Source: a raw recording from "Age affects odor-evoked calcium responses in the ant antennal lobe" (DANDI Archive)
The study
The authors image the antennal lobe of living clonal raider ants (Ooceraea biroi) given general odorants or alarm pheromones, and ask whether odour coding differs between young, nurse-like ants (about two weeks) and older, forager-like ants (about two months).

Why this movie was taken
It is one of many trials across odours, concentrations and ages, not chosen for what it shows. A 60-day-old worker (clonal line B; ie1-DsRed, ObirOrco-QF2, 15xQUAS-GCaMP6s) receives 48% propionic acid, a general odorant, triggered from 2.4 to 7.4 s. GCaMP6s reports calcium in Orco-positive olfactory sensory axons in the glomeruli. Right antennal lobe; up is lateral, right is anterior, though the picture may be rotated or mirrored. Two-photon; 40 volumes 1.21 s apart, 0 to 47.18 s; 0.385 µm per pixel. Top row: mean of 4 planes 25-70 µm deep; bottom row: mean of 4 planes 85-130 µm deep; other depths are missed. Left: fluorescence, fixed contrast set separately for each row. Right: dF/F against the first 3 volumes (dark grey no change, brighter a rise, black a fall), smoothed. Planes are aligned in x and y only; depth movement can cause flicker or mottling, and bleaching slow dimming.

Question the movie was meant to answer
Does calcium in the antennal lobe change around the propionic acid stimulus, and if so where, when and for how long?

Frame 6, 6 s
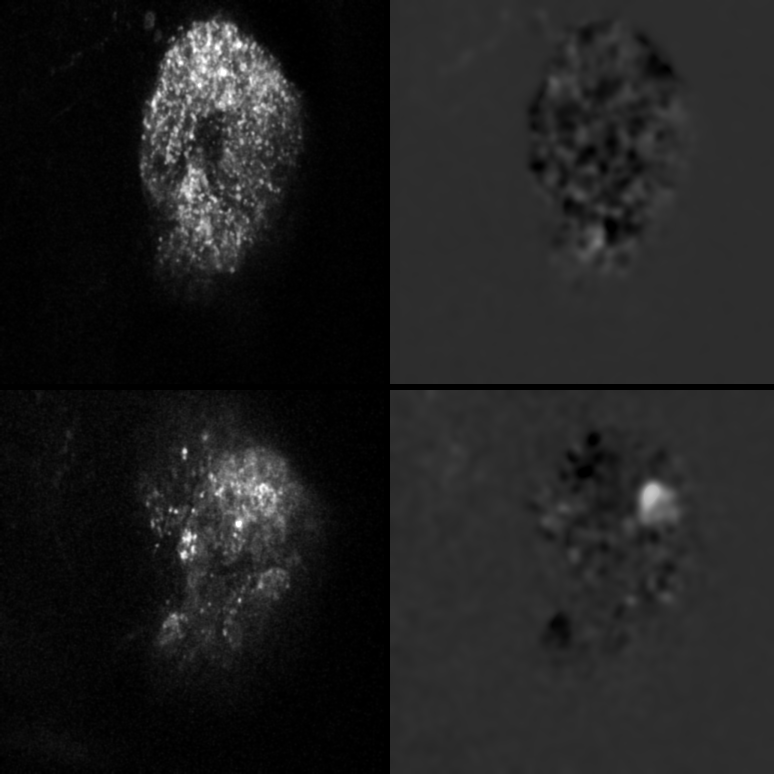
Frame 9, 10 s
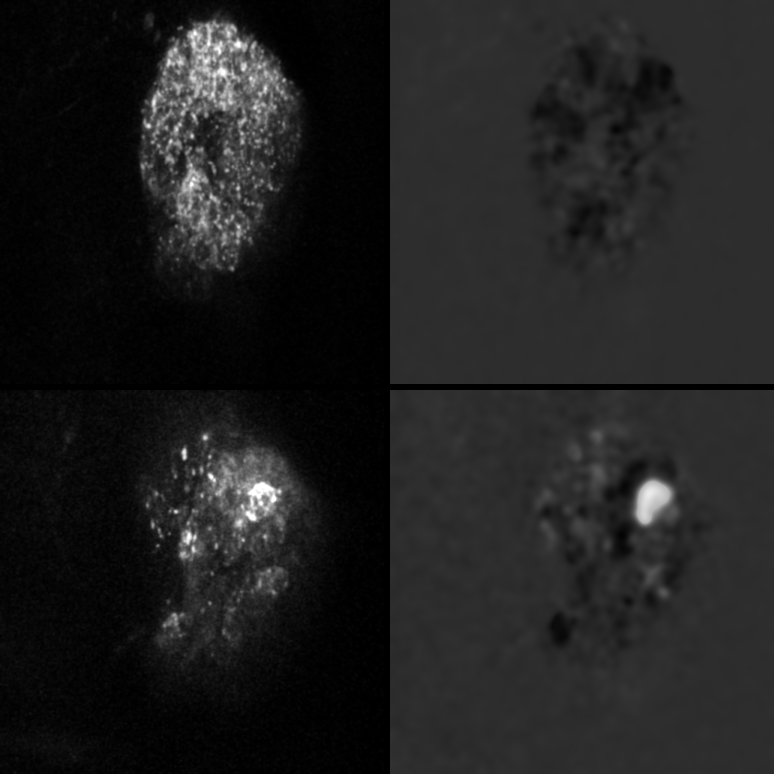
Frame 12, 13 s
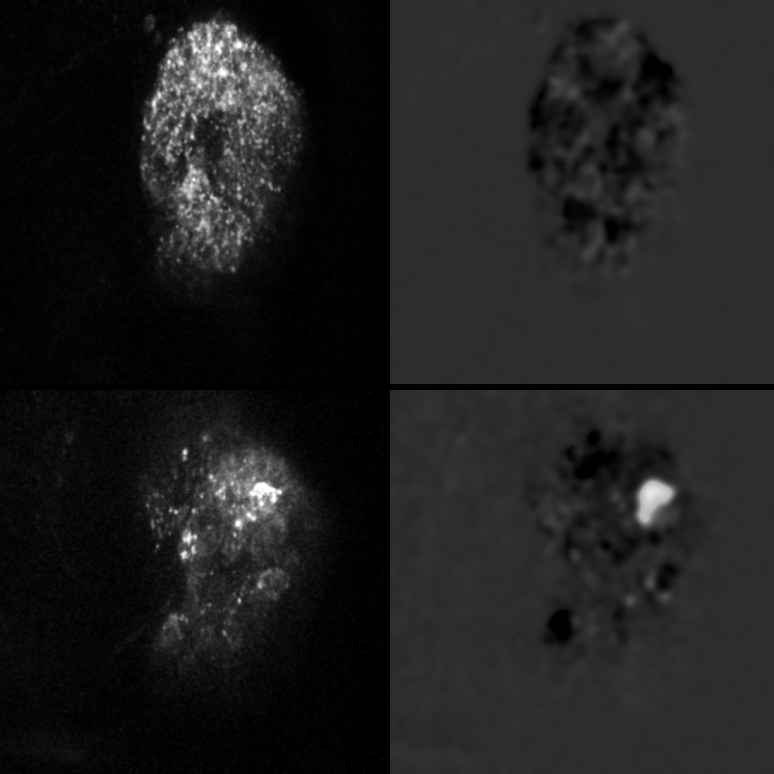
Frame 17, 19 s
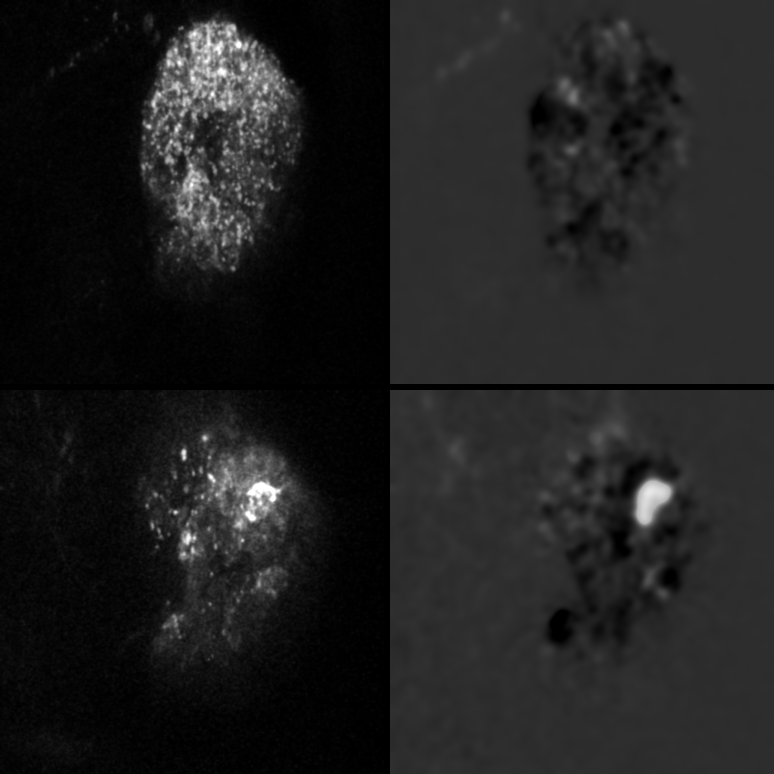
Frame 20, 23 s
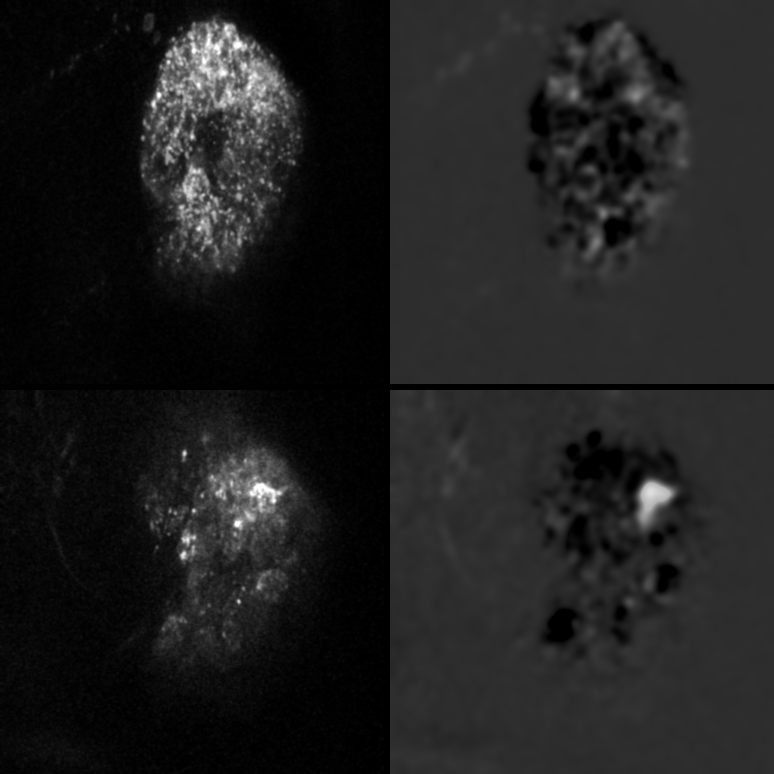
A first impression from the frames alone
Orco-positive axons of one glomerulus hold raised calcium for almost 40 s after a 5 s acid stimulus and recover only partly. Seen: a compact site rises from 5-6 s, plateaus at about 10-21 s through several depth positions, and is lower but still strong at 42-45 s in a similar view. Known: GCaMP6s normally decays within a few seconds of brief firing, so indicator kinetics alone should not give this plateau. Inference: acid may linger at the antenna, the receptor neurons may keep firing without adapting, or terminals may clear calcium slowly. Direct acidification is another possibility, although strong acid would be expected to affect many axons and this rise is confined to one glomerulus.

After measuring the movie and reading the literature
Ant smell signal long outlasts brief acid puff
In one recording of one ant, the sensory nerve endings at a single spot of the smell centre stayed brighter, meaning raised calcium, for at least 40 seconds after a 5-second puff of propionic acid, but some spots in other recordings also fade slowly, so odour clinging to the tubing or antenna is a likely, untested cause.

This rests on one site in one trial of one ant. No repeat, solvent trial or odour trace was available, so the cause is untested.

An ant's olfactory receptor axons converge on small knots, the glomeruli, and their calcium reports how hard one receptor class is driven. In this 60-day-old worker, a 5 s trigger of propionic acid lit one compact site in the deep planes. Fluorescence rose from about 4 s, kept climbing after the nominal end of the trigger and reached about 160% above baseline at 9.7 s, while its surroundings stayed flat or dimmed. Up to 31% of its pixels were clipped, so I read the separately scaled change panel: flat from about 10 to 21 s. That panel compresses large values, so exact levels are approximate.

The later course needs care. The lobe shifted in depth at about 26-40 s, and each row averages four planes 15 µm apart, so the trough and the later rise are largely motion. Averaging and motion could distort the decay but do not explain a rise confined to one fixed spot. Compared with volumes of similar surrounding texture, the site held roughly two thirds to three quarters at 42-45 s and about half at the end. It never returned to baseline, so 40 s is a lower limit.

The same spot in the same ant was silent to 4-methyl-3-heptanone. The one other ant given this acid showed no comparable site, only weak, mostly motion-linked rises; the glomerulus could not be matched and may be missed by the sparse planes.

Is the persistence special? Slow tails appear at 3 of 7 sites in three other movies, including one equally strong response to 4-methyl-3-heptanone that took some 40 s to fade. One weak site was as persistent as this one. But 4 of 7 sites had returned to zero, two beside that slow strong site. This counts against odour simply lingering for every receptor, unless those receptors are less sensitive or moved out of plane.

I favour odour held in the line or on the antenna, at about 55%, with slow receptor shut-off or persistent firing next. Moth work attributing earlier sustained responses to tubing, yet still finding residual activity beyond 15 min, shows how hard these are to separate. Acidification fits poorly with one bright spot; indicator saturation could contribute to the flat top.

The nearest paper is the source itself, which measures to frame 40 and reports one slower decay for another odour. Prolonged receptor-axon calcium is known in Drosophila, and slow responses in ant projection neurons. What remains new is this odour-glomerulus pair and its length. No text I read mentions it; figures were unavailable. The ant's other two acid trials and an odour trace would decide.

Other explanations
1. Persistent firing or slow shut-off of this receptor class after odour has gone: about 25%. For: one glomerulus, long plateau, the 4 of 7 sites that do recover. Against: not separable from lingering odour; different odours and animals; one trial.
2. Slow calcium clearance or indicator saturation at the terminals: about 10%. For: saturation could make a flat top. Against: another site reached +203% and declined smoothly, but baselines differ between sites.
3. Spontaneous event coinciding with the trigger: about 3%. Against: onset falls inside the trigger window; the same site was silent in the other trial of this ant. No repeat trial to exclude it.
4. Acidification, autofluorescence or tissue effect: about 2%. Against: one compact site, no lobe-wide rise.
5. Depth motion, bleaching, plane averaging or display as the whole cause: about 2%. Against: ring and upper planes do not rise during the plateau and the site stays put. These do shape the 25-45 s course.
6. Generic air or solvent response: under 2%; the site is silent to 4-methyl-3-heptanone and the paper says ants were first checked for constant baseline with paraffin oil. No solvent movie was available to test it.

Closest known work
Nearest: PMC11265976 (opened), same dataset; plots multi-second receptor-axon responses and reports one slower decay with age (3-hexanone, PGb). Left as new: only this glomerulus-odour pair and its length, in one trial.
PMC5960692 (opened in passages): Drosophila ORN axons, with propanoic and acetic acid in the panel; a median 27% of ORN responses are 'prolonged' beyond a 10 s stimulus, with near-rectangular odour pulses checked by photoionisation detector. Same: ORN axon calcium outlasting odour. Differs: fly, dilute odour, and the acids gave negative responses in some glomeruli.
PMC11449909 (opened in passages): moth ORNs; attributes previously reported sustained responses to odour stuck to tubing, residual activity to over 15 min; lists prolonged ORN discharge in many insects. Differs: pheromone, spikes.
PMC2841603 (opened in passages): Camponotus fellah projection neurons, slow return over several seconds and some prolonged tonic components; second-order cells, 1 s stimulus, aliphatic odours.
PMC10334690, tried from memory as the previous GCaMP6s ant study: not in the open collection.

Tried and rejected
Clipping as the cause of the plateau: not supported by the unclipped change panel or never-clipped pixels. Whole-lobe brightening: rejected. The dip and rise at 25-45 s as calcium dynamics: mostly depth shift. Upper row over the same spot rises 10-24% after about 25 s, with the depth shift, so not taken as a response, though not proven. 
rec_16037662: of 3 weak sites (+23 to +29% or less at frames 9-14), two already rose at frame 4; the third (y 148, x 236) did not, reached half-level at frame 8 and still held 0.81 at frames 36-38, so a weak slow acid response in a second ant is possible but noisy and unmatched. One of these sites reached +82% later, erratically. 
rec_16034296: a weak noisy site (+28%) was as persistent as the acid site (0.70), which counts against uniqueness; a neighbour was at -0.19. 
My earlier wording that long tails are general to the preparation was too wide: it is 3 of 7 sites. The first cross-movie script failed on array size. Searches for ultra-prolonged or supersustained responses did not return papers recalled from memory, and one further search was refused.

